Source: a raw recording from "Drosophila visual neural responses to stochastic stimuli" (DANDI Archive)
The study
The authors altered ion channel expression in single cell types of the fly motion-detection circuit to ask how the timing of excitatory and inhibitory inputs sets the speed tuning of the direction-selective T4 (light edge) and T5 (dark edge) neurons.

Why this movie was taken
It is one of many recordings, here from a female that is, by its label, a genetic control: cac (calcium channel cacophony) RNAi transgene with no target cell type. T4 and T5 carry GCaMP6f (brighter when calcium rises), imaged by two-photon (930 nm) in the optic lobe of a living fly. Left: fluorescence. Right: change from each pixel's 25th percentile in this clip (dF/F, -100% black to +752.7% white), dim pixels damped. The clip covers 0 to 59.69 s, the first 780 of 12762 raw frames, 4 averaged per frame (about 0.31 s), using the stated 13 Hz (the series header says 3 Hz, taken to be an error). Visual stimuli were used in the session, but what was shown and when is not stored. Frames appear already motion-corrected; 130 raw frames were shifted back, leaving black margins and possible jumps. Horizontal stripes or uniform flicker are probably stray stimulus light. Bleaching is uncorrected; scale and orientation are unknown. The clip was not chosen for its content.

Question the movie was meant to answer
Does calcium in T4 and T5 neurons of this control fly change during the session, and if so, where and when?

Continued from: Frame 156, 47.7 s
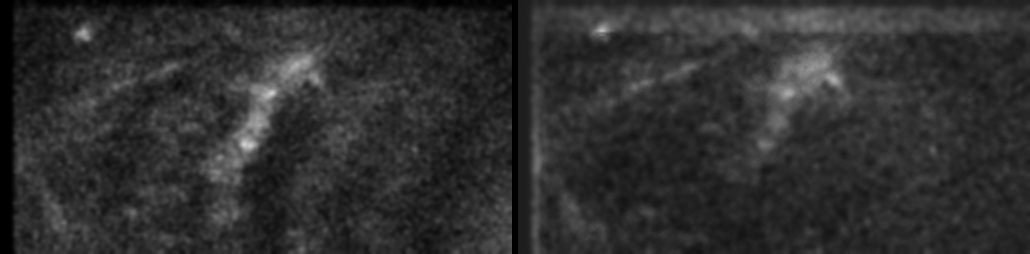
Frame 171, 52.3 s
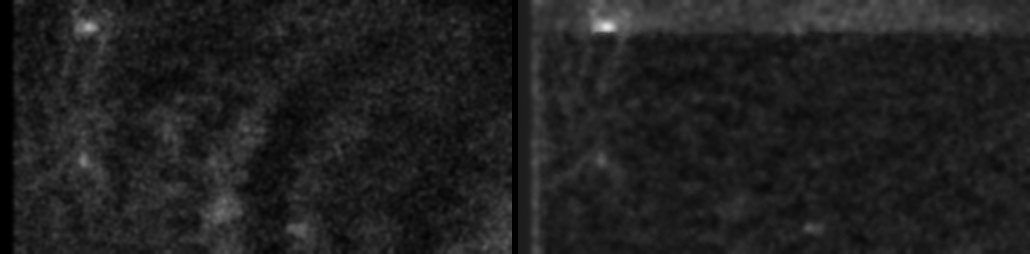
The T4/T5 band returns to near resting calcium. The elevated arm at its upper end leaves the imaged area's edge as a fading patch at 48.0 s and is gone by 48.6 s, a loss that GCaMP6f can show in this dataset. The band looks somewhat blurred at 48.6 s, so slight defocus may add to it. From 49.2 s the band and dark gap sharpen again while dF/F along them stays nearly flat, so what shows is resting labelled anatomy.

The background light falls from about 48 to 52 s, which points to a dark edge crossing the screen and makes T5 the likelier source of the preceding sweep. Weak activity continues as the light falls. A slanting process far from the band strengthens from 49 s, stays bright to 52 s and has company from other thin processes. In another control fly, straight processes brighten at 48.6 to 51.1 s, so these are probably neurites carrying calcium, although depth may drift too.

One small site across the gap's lower end, near where the hooked body flared, peaks at 50.5 s and stays weakly elevated to 52.3 s, probably minor local activity.

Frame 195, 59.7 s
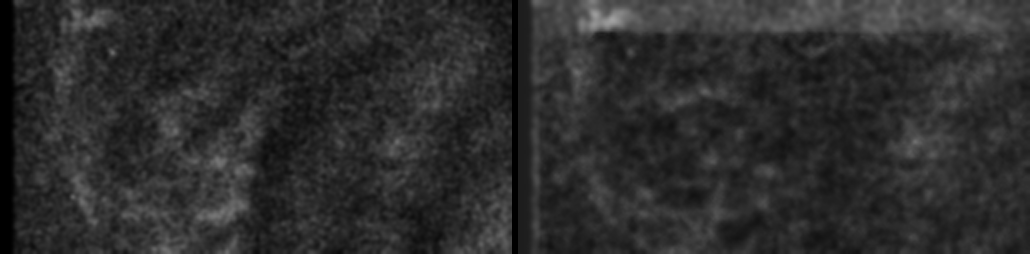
After a quiet spell, T4/T5 neurons near the arched arbor respond again. The screen's stray light is low and flat to 56.6 s. At 54.8 to 55.4 s an oblique streak brightens weakly across the gap, but at 55.1 s the tissue loses its resting pattern and no other fly is active then, so this is more likely a passing change of depth than a calcium rise.

From 56.3 s spots along the arch brighten while dF/F nearly everywhere else stays flat. Between 57.2 and 57.5 s they more than double into a continuous curved process with a compact body below, peaking at 57.8 s. The band and gap hold their place and pattern, the background light begins to rise, and three other control flies respond within the same second or two. A light edge reaching these cells, probably T4, explains this well.

The signal decays from 58.2 s. By 59.4 to 59.7 s the tissue is blurred and displaced, so the last of the fading cannot be read as calcium decay alone, nor the diffuse elevation across the gap as a response.

Overall, these control neurons respond repeatedly and locally, at times shared with other flies, so most of the strong signals are visual responses even though motion distorts some of their shapes.

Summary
T4 and T5 dendrites compare timed inputs from neighbouring points in space. From other work, a preferred moving edge depolarises them, calcium enters, and GCaMP6f brightens. The cacophony RNAi has no target here, so their calcium channels should be intact.

The neuropil was near rest at 0 to 8, 14.5 to 19.4, 40 to 42.5 and 52.6 to 56 s. Between these came bouts of local activity: 8.3 to 13.5, 20.6 to 26.5, 32 to 37, 46 to 48 and 56.3 to 59 s. Several were ordered sweeps. Calcium stepped from the upper to the lower end at 11.4 to 13.2 and 24.0 to 26.2 s, and from the lower to the upper end at 34.5 to 36.0 and 46.5 to 48.0 s, each crossing taking about 1.5 to 2 s.

Diffuse background, probably stray stimulus light, rose during the first, third and fifth bouts and fell during or after the second and fourth. In the long pauses it was nearly constant. Four other control flies followed the same light course and were active at largely the same times.

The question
Yes. Calcium in T4/T5 neurons changes repeatedly and locally, mainly in the band beside the dark gap, the arched arbor next to it and, more weakly, neuropil across the gap. Because separate flies respond at the same times, the main bouts are very probably visual responses, although the stimulus is not recorded. Rising light suggests light edges and T4, falling light suggests dark edges and T5; without stimulus records or orientation this remains an inference.

Motion limits shape and size more than occurrence. Tissue kept its resting pattern through the sweeps at 24.0 to 26.5 and 46.5 to 47.7 s, but was displaced near 12 s and poorly matched from 27 to 34, 35.4 to 38 and after 59 s. The missing image strips near 10.5, 22.5 and 28 s do not show large brain movements, since the remaining tissue was little displaced in the first two. The streak at 54.8 s is probably depth change. The strongest peaks exceed the display range, so their sizes are lower limits. One control clip cannot show an effect, or lack of effect, of the transgene.

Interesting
1. The bouts are shared by five flies. Their agreement in time was better than for any shifted alignment of this clip, and tissue in the three other flies checked for movement stayed within small limits. Confidence in a shared stimulus is high; confidence in the light-edge and dark-edge assignment is moderate. Logging the screen and imaging T4 and T5 separately would test it.

2. The first two sweeps ran downward and the later ones upward, in this fly and in another whose tissue held still. This is what a retinotopic map would show if an edge moved one way and then the other. Confidence is moderate to high; a slower downward shift at 32 to 34 s, seen in both flies, is unexplained. Fast volumetric imaging with a calcium-insensitive red marker, while edge direction is reversed, should settle it.

3. Thin, straight processes brightened during bouts here, and similar ones did so in two other flies. They are therefore probably axons or cell-body fibres carrying calcium, less likely tracheae. Confidence is moderate, because focus also changed here. A membrane marker, and unlabelled flies to test autofluorescence, would distinguish them.

